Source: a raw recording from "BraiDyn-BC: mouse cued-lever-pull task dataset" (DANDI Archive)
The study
25 mice were imaged over 15 sessions while learning to pull a lever with the right forelimb within 1 s of a tone and hold it for water. The collection was made to relate cortex-wide activity to movement and behavioural change during learning.

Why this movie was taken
Training day 8; awake, head-fixed male VGluT1-Cre::Ai162 mouse, 202 days old. GCaMP6s in excitatory neurons reports population calcium, not single cells, through the intact skull. Olfactory bulbs top, visual cortex bottom, left hemisphere left. Left panel: blue-excited fluorescence, fixed contrast. Right: blue minus violet dF/F (reduces blood-flow signals; some remain on vessels), against each pixel's 25th percentile in this clip, -5.3% black to +23.8% white. 199 frames, 0 to 59.4 s, about 0.3 s apart, each averaging 9 raw frames, so fast events blur. Scale not recorded. Tones (0.2 s, each followed by a successful pull): 3.9, 16.7, 23.9, 50.2 s. Water: 4.2, 17.0, 24.1, 50.5 s. Lever bouts: 0.0-0.3, 4.1-9.2, 12.5-13.3, 16.8-20.6, 24.0-28.5, 31.1-32.1, 35.0-35.7, 38.9-40.4, 41.6-41.9, 45.8-46.7, 50.3-53.5, 56.5-57.2 s. Licks accompany most bouts; a load sensor tracked body movement.

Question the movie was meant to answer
Does cortical activity change around tones, pulls, licking or other movement, and if so where and when?

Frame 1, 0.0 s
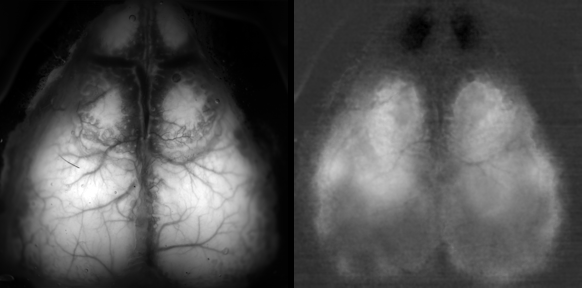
The dorsal cortex of this awake mouse is seen through intact skull: both hemispheres flank the midline sinus, with frontal motor areas behind the olfactory bulbs, somatosensory areas further back and to the side, and visual cortex at the rear. Excitatory neurons carry GCaMP6s, whose fluorescence rises as spiking and synaptic input raise calcium, so each patch pools the cell bodies and neuropil of many neurons. Motor and sensory areas are reciprocally connected, and each hemisphere mainly controls and senses the opposite limbs. The recording tests whether tones, right-forelimb pulls, licking or other movements recruit these networks, and where.

The cortex is already active as the clip opens, at the end of a lever bout with licking; the start of that bout, and any tone for it, may precede the clip. Frontal motor cortex is raised on both sides, as are lateral zones that are probably face and mouth somatosensory cortex, while posterior, largely visual cortex stays nearer its baseline. The left hemisphere is stronger, particularly in a patch behind motor cortex that is probably limb somatosensory cortex, which fits right-forelimb use. One frame cannot separate motor command from touch, posture or arousal, and slow GCaMP6s may carry over earlier activity. The bulbs' dark signal may be residual haemodynamics rather than neuronal silence.

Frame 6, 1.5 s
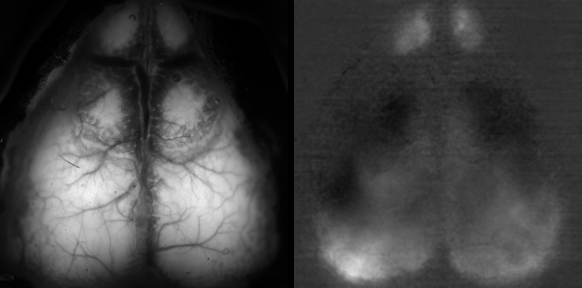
As the lever bout ends at 0.3 s, sensorimotor cortex quiets and activity shifts to the rear. The lateral, probably face and mouth, zones peak on both sides at 0.3 s and then fade. Frontal motor cortex declines too, while the probable limb somatosensory patch on the left stays visible longer, perhaps because paw touch or posture feedback outlasts the motor drive. GCaMP6s clears calcium signals over hundreds of milliseconds, so spiking probably fell faster than the signal. By 1.5 s both frontal areas and a left lateral patch, perhaps whisker cortex, are near or below their clip baseline, through reduced firing or residual blood-flow signal.

Left posterolateral, probably visual, cortex begins rising at 0.6 s, is strong by 0.9 s and persists; the right rises more weakly. No tone or lever bout accompanies this, so visual input, an eye movement or spontaneous activity are all possible. The bulbs swing from dark to bright, from sniff-related activity or haemodynamics.

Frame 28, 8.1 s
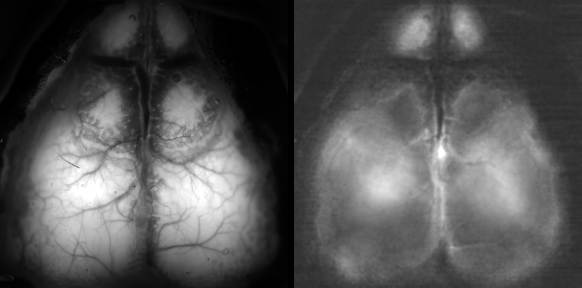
The rewarded trial recruits a broad sensorimotor network from a quiet cortex. The posterior, probably visual, activity persists at 2.7 s but is gone by 3.6 s, when both sides dip below baseline, the right further. After the tone (3.9 s), pull and water (4.2 s), frontal motor, lateral face and mouth, and limb somatosensory areas rise from 4.2 s and are strongly raised on both sides by 4.8 s; posterior cortex rises with them, to about 9%. Tone, pull and reward fall too close together to separate their contributions; licking, recorded from 4.1 to 5.7 s, fits the bilateral lateral activity.

The frontal signal then declines while the left limb patch strengthens to about 20% at 6.0 s and remains there at 8.1 s, during the continuing lever bout. Its focus moves backward and toward the midline by 5.4 s, the direction from forelimb to hindlimb cortex in other mice (PMC10097678). Posture and trunk or hindlimb input therefore probably join right-paw contact in maintaining it, while the load sensor registers strong body movement. The right hemisphere stays active too, so this is not purely contralateral control.

The midline sinus brightens mildly from 6.6 s, then jumps at 8.1 s within 0.3 s. Vessels contain no labelled neurons, and a step this abrupt fits a rapid blood-volume change or movement residue better than a slow flow response.

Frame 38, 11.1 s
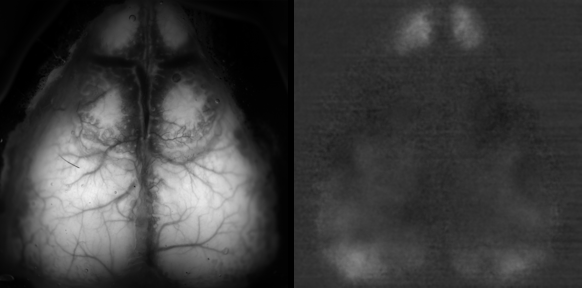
The sensorimotor network makes one last push, then shuts down as the lever bout ends at 9.2 s. At 8.4-8.7 s frontal motor and lateral, probably face and mouth, cortex strengthen again on both sides alongside the left limb patch, together with renewed lick contacts (8.2-8.7 s). Frontal and lateral activity recedes first; the limb areas remain raised at 9.6 s, then fall steeply by 10.2 s and are near baseline by 11.1 s. As after the first bout, limb cortex outlasts frontal cortex, consistent with lingering touch or postural feedback, though GCaMP6s decay also prolongs the signal.

The sinus signal largely disappears by 8.7 s while cortex stays bright, so a shared vascular origin looks unlikely for most of the limb signal.

Posterolateral, probably visual, cortex rises again on both sides as sensorimotor activity falls, peaking near 10.2 s at about 13% on the left and 9% on the right, then declines. It repeats the rise after the first bout, but it also rose during the trial, so quiet alone does not explain it; visual input or eye movements remain possible. The bulbs dim around 9.0 s and recover by 9.6 s, perhaps with altered sniffing or blood flow.

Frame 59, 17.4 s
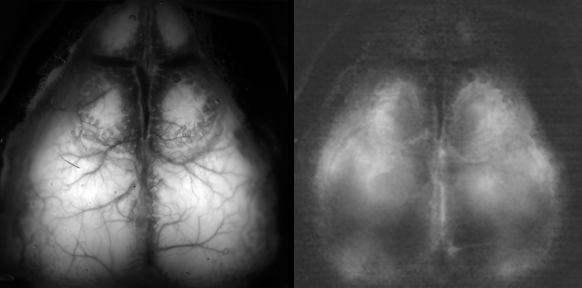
The sensorimotor network is recruited twice, first by an untoned lever bout and then by a rewarded trial, so neither tone nor water is needed to engage it. At 13.2 s, late in the 12.5-13.3 s bout, frontal motor, limb and lateral, probably face and mouth, cortex are raised on both sides, the lateral zones most. Lick contacts (12.6-13.2 s) accompany the lever movement, so both are likely drives, though arousal could contribute. By 14.4 s the frontal areas have dipped below baseline while limb cortex retains a faint signal, the same order as before.

Posterolateral, probably visual, cortex also strengthens with the bout, from 12.6 s. It still persists, mainly on the left, at 15.3-16.2 s, while much sensorimotor cortex is below baseline.

By 17.4 s, after the tone (16.7 s), pull and water (17.0 s), the motor and limb areas are strongly active again. The sinus and its tributaries brighten already at 16.8 s, as the bout begins and before most of the cortical rise. Sinus brightening also marks the start of the untoned bout at 12.6 s. A signal that leads the cortical activity cannot be a slow flow response to it; a rapid blood-volume change with the onset of movement is likelier.

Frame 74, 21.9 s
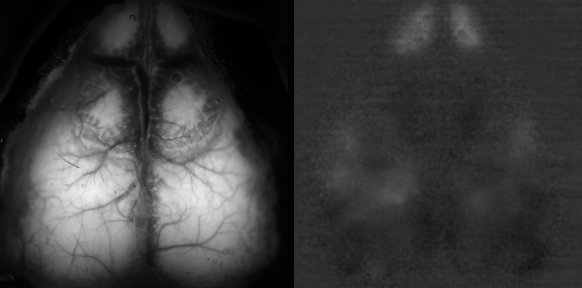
The rewarded trial moves from broad sensorimotor recruitment to a sustained, left-dominant limb response. Frontal activity weakens by 18.0 s while left limb somatosensory cortex climbs from about 12% to 22%; the right stays near 13%. On both sides the focus shifts backward and toward the midline by 18.6 s, the direction from forelimb to hindlimb cortex in other mice (PMC10097678), so posture probably contributes as well as paw contact. The lateral, probably face and mouth, zones stay strong through 18.9 s, matching the lick contacts (16.9-19.0 s). Both limb areas then ease only slowly, the left staying higher, and fall together after the lever bout ends at 20.6 s; most cortex is near or below baseline by 21.9 s.

Posterior, probably visual, activity has largely faded by 18.9 s and does not rebound, so it does not reliably follow bouts. The bulbs begin to rise at 19.8 s while limb cortex is still high, peak at 20.7 s and fall along with cortex, perhaps with sniffing or blood flow. The sinus brightens again only briefly at 20.1-20.4 s, further favouring movement or rapid blood-volume change.

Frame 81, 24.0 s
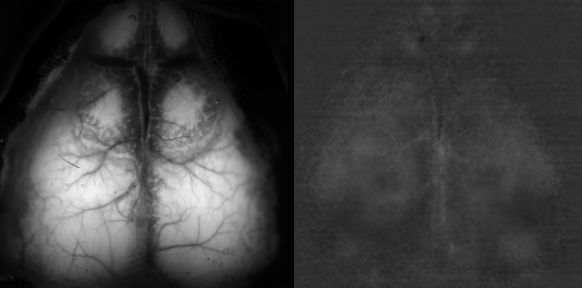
Sensorimotor cortex falls into its deepest quiet yet, then is lifted by the next trial. First, at 22.2 s, frontal motor and lateral, probably face and whisker, areas rise weakly on both sides with no tone, lever bout or lick contact. The load sensor registers almost no body movement from 22 to 24 s, so a whisker or small mouth movement is likelier than a postural one. Limb cortex is already dimming, and by 22.8 s it and neighbouring sensorimotor cortex are far below baseline in both hemispheres. The dip probably reflects a shared drop in excitatory firing during stillness, though imperfectly corrected blood volume could deepen it. Its symmetry, after left-dominant activity, argues against a purely local after-effect. By 23.4-23.7 s only the limb core remains clearly dark.

A small left posterior, probably visual, patch is active from 22.5 to 23.4 s, so it can rise while sensorimotor cortex is suppressed. The bulbs fade and then darken.

At 24.0 s, around the tone (23.9 s) and pull, cortex rises weakly and diffusely. The sinus brightens simultaneously, so movement or blood-volume residue probably contributes.

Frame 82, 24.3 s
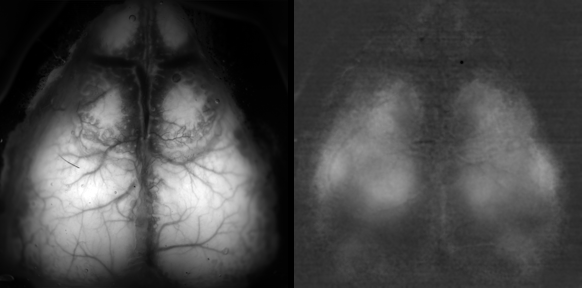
The rewarded trial recruits the sensorimotor network within a single 0.3 s step. Frontal motor, limb and lateral, probably face and mouth, cortex all rise strongly on both sides just after the tone (23.9 s), the start of the pull (24.0 s) and water (24.1 s), as licking begins. Motor command, paw touch and licking probably converge here, with any response to the tone, but this sampling and slow GCaMP6s hide their order. The limb area lights up together with frontal cortex, so it outlasts frontal activity in earlier bouts without clearly starting later.

The left limb core swings furthest, from slightly darker than its surroundings to among the strongest signals, and exceeds the right, as expected for right-forelimb use. The preceding dip therefore left this circuit fully excitable. Cortex beside the midline and most posterior, probably visual, cortex stay low, so this is not a uniform arousal signal.

The sinus fades as cortex brightens, which argues against blood volume or tissue movement as the main source.

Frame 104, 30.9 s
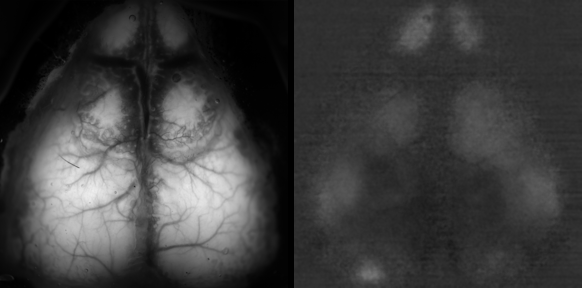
The rewarded trial settles into sustained limb-cortex activity, spreads in the right hemisphere as the lever bout ends, then collapses. Frontal motor, lateral face and mouth, and limb areas strengthen together by 24.6-25.5 s. Frontal and lateral activity then eases while the left limb core stays high through 28.8 s, consistent with continued right-paw contact or posture. Left posterior, probably visual, cortex dips below baseline during this period.

From 28.2 s, in the last moments of the bout (24.0-28.5 s), right limb cortex brightens, and by 28.5-28.8 s it matches the left. The sinus flares with it at 28.2-28.5 s, while the load sensor registers strong body movement. Left-paw use or a whole-body adjustment at release could explain this. Most activity is lost by 29.7 s, too abruptly for a slow blood-flow response alone.

By 30.9 s limb cortex is back at baseline, yet frontal, more strongly on the right, and lateral zones are weakly raised. This resembles 22.2 s and falls around the next bout's onset (31.1 s), so preparation, early movement or mouth activity are possible. A left posterior patch reappears. The bulbs are already raised at 25.5 s and peak near 30.0 s, so they do not simply oppose cortex.

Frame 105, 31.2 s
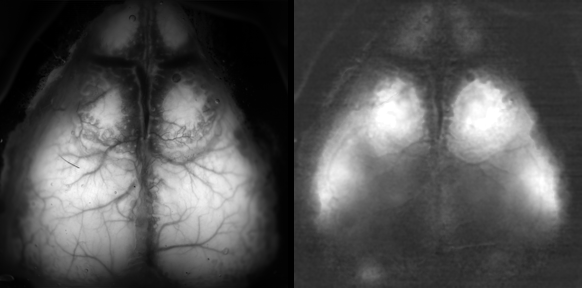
Frontal motor cortex and the lateral, probably face, zones switch on strongly in both hemispheres, to about 20%, as an untoned lever bout begins (31.1 s), while limb cortex joins only weakly, at about 5-6%. These are the areas that were weakly raised at 30.9 s, so that faint pattern was probably the start of this event, from preparation or early movement. Unlike at 24.3 s, when limb and frontal cortex rose together, the limb rise is about a quarter of the frontal one, so the two can be recruited to very different degrees.

The near-symmetric pattern fits a face movement better than a right-forelimb command alone. Lick contacts begin at 31.2 s, but the lateral activity extends from probable mouth cortex back into probable whisker cortex, so whisking may accompany licking. Alternatively, motor drive may be leading paw feedback, and limb cortex may follow.

The sinus stays dark, and the rise is large within 0.3 s, so neuronal calcium is the likelier main source, although fine vessel edges suggest slight movement. The left posterior patch and bulbs weaken slightly, arguing against uniform arousal.

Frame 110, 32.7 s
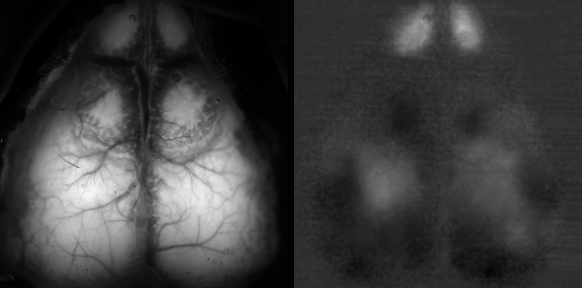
Activity passes from frontal and face cortex to limb cortex, as the previous note's alternative proposed. Frontal motor and lateral, probably face and mouth, areas drop sharply by 31.5 s, while the lever bout is still under way, so their burst marks its start better than its full duration. Limb cortex meanwhile rises on both sides, and its left core is the strongest cortical signal by 32.1 s, as the bout ends. Slow GCaMP6s decay cannot explain a rise while frontal signal falls, so limb neurons were probably recruited later, by paw touch, movement feedback or a postural change. The left bias again fits right-forelimb use.

By 32.7 s the left limb core is fading but still raised, whereas paired frontal spots, the lateral zones and posterior, probably visual, cortex are below baseline. Reduced firing or residual blood-volume signal could underlie these dips.

Both olfactory bulbs brighten markedly by 32.4 s as cortex quiets, perhaps with renewed sniffing or a haemodynamic change.

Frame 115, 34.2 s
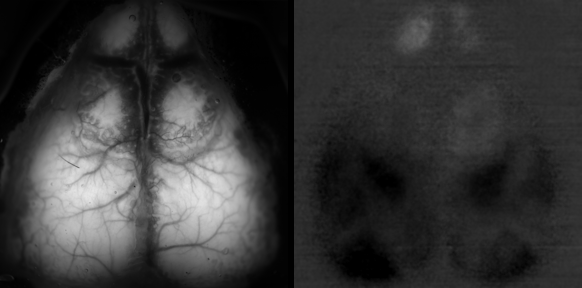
After the untoned bout, sensorimotor cortex drops into a deep bilateral quiet and then recovers from the front. The left limb signal is almost gone by 33.0 s. By 33.3 s the frontal dips have merged with those in lateral, probably face and mouth, cortex, and by 33.6 s most sensorimotor cortex is far below baseline on both sides, while cortex beside the midline is much less affected. As at 22.8 s, this probably reflects a shared fall in excitatory firing during stillness or lower arousal, perhaps deepened by uncorrected blood volume.

Frontal cortex recovers quickly, reaching about baseline by 34.2 s and slightly above it on the right, while both limb cores stay dark. That repeats the earlier order, in which limb cortex recovers last. The next bout is still 0.8 s away, so preparation is possible but unproven.

Posterior, probably visual, cortex also darkens, and its left side remains low at 34.2 s, so it does not always rise when sensorimotor cortex quiets. The bulbs fade, the right faster than the left, so their drive or haemodynamics are not fully shared.

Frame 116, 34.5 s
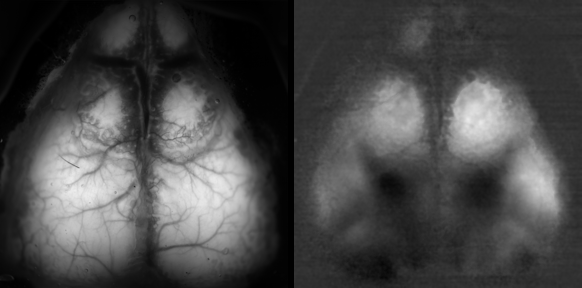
Frontal motor cortex and the lateral, probably face, zones switch on in both hemispheres within one 0.3 s step, about half a second before the next lever bout (35.0 s) and with no tone. The faint right frontal rise at 34.2 s was probably the start of this event. The lever is not yet moving, so pull feedback cannot be the cause. Lick contacts are also still absent, and on the right the rear, probably whisker, part of the lateral zone is strongest, so whisking is a good candidate. Preparation to pull, or a mouth or postural movement that the sensors miss, could also contribute.

Both zones are stronger on the right, opposite to the bias expected from a right-forelimb command, so a face or whole-body action seems likelier than a pull command alone.

Both limb cores stay dark beside this activity, a clearer separation than at 31.2 s: frontal and face circuits can be driven while limb cortex remains quiet. The sinus stays dark and the bulbs weaken, so a general blood-volume or arousal change explains this poorly. Left posterior, probably visual, cortex remains partly below baseline.

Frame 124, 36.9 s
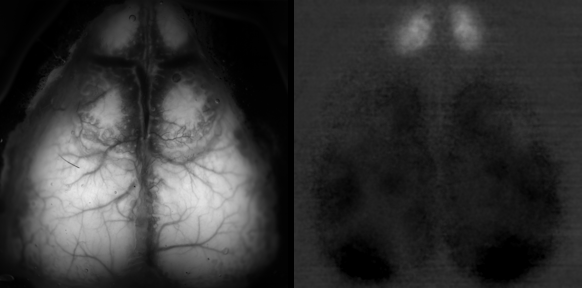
The early frontal and face event carries into the lever bout (35.0-35.7 s), then gives way to limb cortex and a cortex-wide quiet. Frontal and lateral zones stay strong at 34.8 s, still right-dominant, with the limb cores dark. By 35.4 s both have weakened and the limb cores have recovered, consistent with paw touch or movement feedback once the lever moves. The broad lateral activity contracts to a small, slightly more anterior focus on each side, sharpest at 35.7 s, just as lick contacts are recorded (35.1-35.6 s). This probably marks a shift from whisker or general face cortex to mouth cortex. Limb cortex peaks last, at about 8% on the left at 36.0 s, when frontal activity has halved, repeating the front-to-limb order seen at 31.2-32.1 s; left mouth cortex is still slightly stronger.

By 36.6 s nearly all cortex is below baseline, and by 36.9 s the dip is deepest in posterior, probably visual, cortex on both sides, unlike the earlier sensorimotor-centred dips. Reduced visual drive, lower arousal or residual blood-volume signal could contribute. The bulbs brighten through the bout and stay bright afterwards, perhaps with sniffing, so this is not a brain-wide loss of signal.

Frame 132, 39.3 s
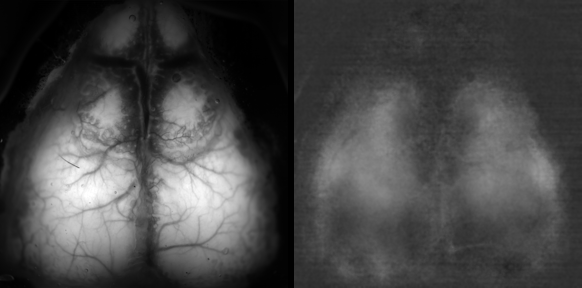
Sensorimotor cortex passes through a deep quiet whose low point differs between areas, and is then recruited together by an untoned lever bout (38.9-40.4 s). At 37.2-37.5 s a small left lateral patch, perhaps whisker cortex, rises briefly while posterior, probably visual, cortex is still deeply suppressed. By 37.8 s the visual dip has shrunk and the deepest one sits in both limb cores; frontal and lateral face cortex reach their low points at 37.8-38.4 s. Visual cortex clearly leads, but limb and frontal minima lie within a frame or two of each other. One uniform arousal change explains the visual lead poorly, though uncorrected blood volume may contribute.

At 38.4 s limb cortex is already near baseline while frontal and lateral zones remain dark, so limb cortex does not always recover last.

Cortex rises diffusely at 39.0 s, and by 39.3 s frontal, limb and lateral areas are moderately active on both sides, at about 5-10%, as lick contacts (39.0-39.5 s) accompany the lever movement. Midline cortex stays low. A posterior vessel brightens, suggesting slight tissue movement or blood-volume change. The bulbs fade steadily beforehand, perhaps with sniffing or blood flow.

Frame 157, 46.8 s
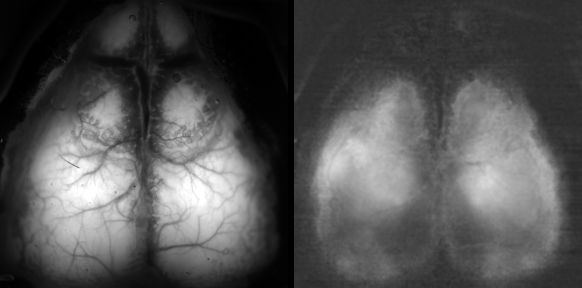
Two untoned lever bouts end in an unusually strong, bilateral response confined largely to limb cortex, followed by a long quiet and then renewed recruitment. At 40.5 s, just after the first bout (38.9-40.4 s), frontal cortex has faded while limb cortex stays raised. Left posterolateral, probably visual, cortex peaks near 23% within a broader posterior rise, perhaps with visual input or an eye movement; bright vessels suggest some movement or blood-volume residue.

By 41.7-42.0 s, during and just after the brief next bout (41.6-41.9 s), both limb cores reach about 20-24%, the right at least matching the left. Frontal cortex stays near 2-3% and mouth cortex near 6-7%, and the lick sensor records no contact. Limb cortex can therefore be driven with little frontal or face activity. The load sensor is high from 40 to 42 s, so whole-body adjustment or two-paw use fits better than right-forelimb action alone. By 43.2 s only small limb patches nearer the midline and rear remain, perhaps hindlimb or trunk cortex.

At 44.4-44.7 s the bulbs and left visual area, both strongly raised earlier, are well below baseline, through reduced drive or haemodynamic undershoot. A right posterior patch rises alone by 45.6 s, so visual activity is not always left-led. At 46.8 s, just after another bout with licking (45.8-46.7 s), frontal, lateral and limb cortex are active together bilaterally.

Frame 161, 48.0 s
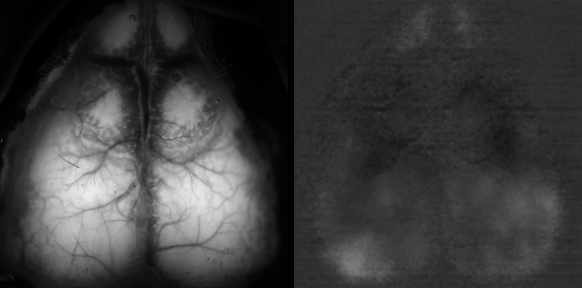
The sensorimotor network shuts down from front to back after the 45.8-46.7 s lever bout, leaving activity only in posterior cortex. Frontal motor cortex beside the midline fades first, by 47.1 s, while both limb areas stay strong, the right at least matching the left. This again suggests posture or two-paw use rather than right-forelimb feedback alone. Frontal cortex is near baseline by 47.7 s. By 48.0 s a band from frontal to probable forelimb cortex is below baseline on both sides, while faint patches persist behind it, perhaps in hindlimb or trunk cortex, as at 43.2 s. Lingering postural input could maintain them, but slow GCaMP6s decay may suffice.

The surviving posterior activity is asymmetric: a left posterolateral, probably visual, focus sharpens at 48.0 s, while the right signal lies further forward and lateral, perhaps in whisker or association cortex. Separate local inputs fit this better than one arousal signal.

Both bulbs brighten from 47.1 s and fade by 48.0 s, repeating their rise as cortex quiets, perhaps with sniffing or haemodynamic change.

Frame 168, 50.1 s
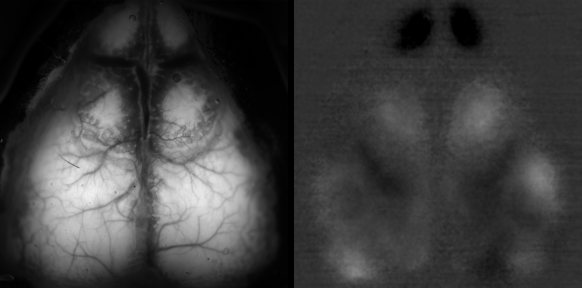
Sensorimotor cortex passes through a faint front-and-face event, then a deep bilateral quiet, and reawakens around the next tone (50.2 s). At 48.3 s, with no tone, lever bout or lick contact, small frontal spots (about 2%) and lateral, probably face and whisker, zones rise on both sides while the limb cores darken. The load sensor registers almost no body movement from 48 to 50 s, so whisking is a better candidate than a postural movement. Cortex flanking the midline, perhaps retrosplenial, also rises slightly.

By 49.2-49.5 s most limb and face cortex is far below baseline, probably from a shared fall in excitatory firing, while midline and visual cortex are spared. The bulbs darken from 48.6 s and stay dark, so they need not brighten when cortex quiets.

At 49.8 s right frontal cortex has only returned to baseline and both lateral zones are still below it. Clear activity appears in the 50.1 s frame, in frontal cortex on both sides and most strongly in the right lateral zone. That frame averages activity up to 50.4 s, so it includes the tone and the start of the lever bout (50.3 s), and whether the rise began before the tone cannot be told. The right bias does not fit a right-forelimb command alone; facial movement, preparation or a tone response could each contribute.

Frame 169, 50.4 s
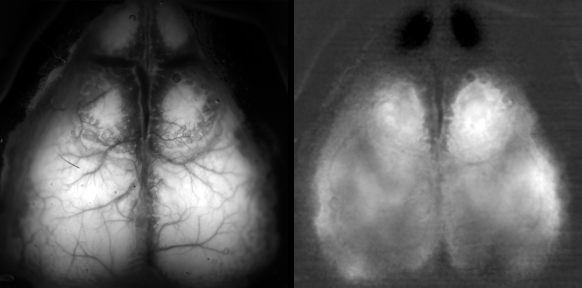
Around the tone and pull, patchy, right-led activity becomes a broad recruitment of the dorsal cortex within one 0.3 s step. Frontal motor cortex rises strongly on both sides and the left lateral, probably face and whisker, zone joins the right, so the event under way in the previous frame is greatly amplified as the lever bout starts (50.3 s). Pull command and lick preparation probably add to it. Water (50.5 s) comes too late to have started the rise, though averaging may include its arrival and the first lick.

Both limb cores climb from below baseline to about 12-13%, at least as high as at 24.3 s, but frontal cortex rises much further, to about 17% on the left and 23% on the right. What sets this trial apart is therefore the stronger frontal and face drive, not a weak limb response. The right bias persists, so right-forelimb command alone explains this poorly.

Midline cortex also rises, suggesting a more global arousal component, but sharp vessel and skull edges suggest slight movement or blood-volume residue, which could inflate the diffuse part. The bulbs stay dark.

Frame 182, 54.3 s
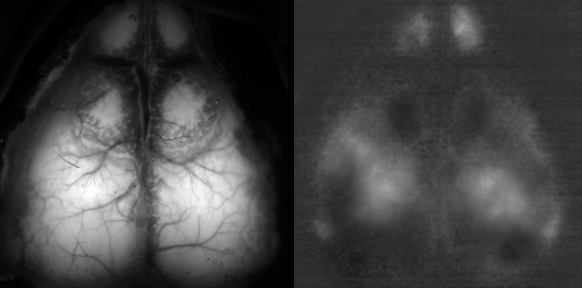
The rewarded trial moves from frontal recruitment to licking-related cortex, then to sustained limb activity. By 51.0 s, just after water (50.5 s) and as licking runs (50.5-52.6 s), the strongest frontal activity has shifted away from the midline to anterolateral motor cortex on both sides, probably near the mouth field engaged in licking in other mice (PMC10255067). Anterior lateral, probably mouth, cortex strengthens too, while the zone behind it, probably whisker cortex, weakens. Lick drive and mouth feedback therefore probably replace the earlier whisker or preparatory activity.

Medial frontal cortex drops first, by 51.6 s. The limb cores become the strongest cortical signals by 52.2 s, the left leading, as expected from right-paw contact. As the bout ends (53.5 s), the right limb response strengthens to nearly match the left and extends backward and laterally, resembling the release at 28.8 s; a postural adjustment is likely. Both cores persist at 54.3 s while medial frontal cortex is at baseline.

The bulbs climb steadily from deep darkness to bright, the right more strongly, perhaps with sniffing or haemodynamic recovery.

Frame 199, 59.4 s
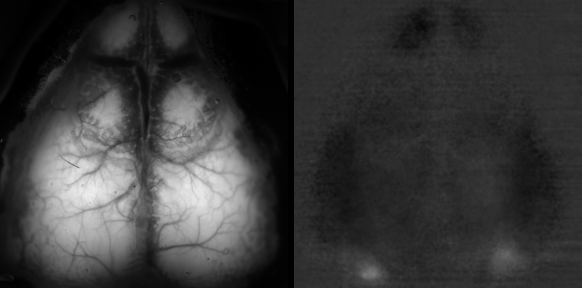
The sensorimotor network completes one more cycle of quiet, recruitment and quiet, again without a tone. At 54.9-55.2 s limb and face cortex is slightly below baseline on both sides, while medial frontal cortex recovers first. Frontal and lateral face cortex then rise weakly, to about 3-4%, at 55.5-55.8 s while limb cortex stays quiet. This rise is fading by 56.1-56.4 s, before the lever bout (56.5-57.2 s). With no lick contact, a whisker movement is possible, and the gap makes continuous preparation for the pull less likely.

By 57.0 s frontal, lateral and limb areas are strongly active together, with right limb cortex exceeding the left (13% against 8%), suggesting whole-body or two-paw movement. The sinus brightens at bout onset (56.7 s) and fades by 57.3 s, but cortex stays high at 57.6 s, so neuronal calcium probably dominates. At 58.5 s medial frontal cortex is below baseline while faint limb and right anterolateral, perhaps licking-related, signals remain.

Finally, both lateral zones are suppressed while small posterior, probably visual, foci stay active in each hemisphere. The bulbs peak at 58.2 s, then darken. Across the clip, sensorimotor activity follows movement more consistently than tones, whose separate contribution remains unresolved.

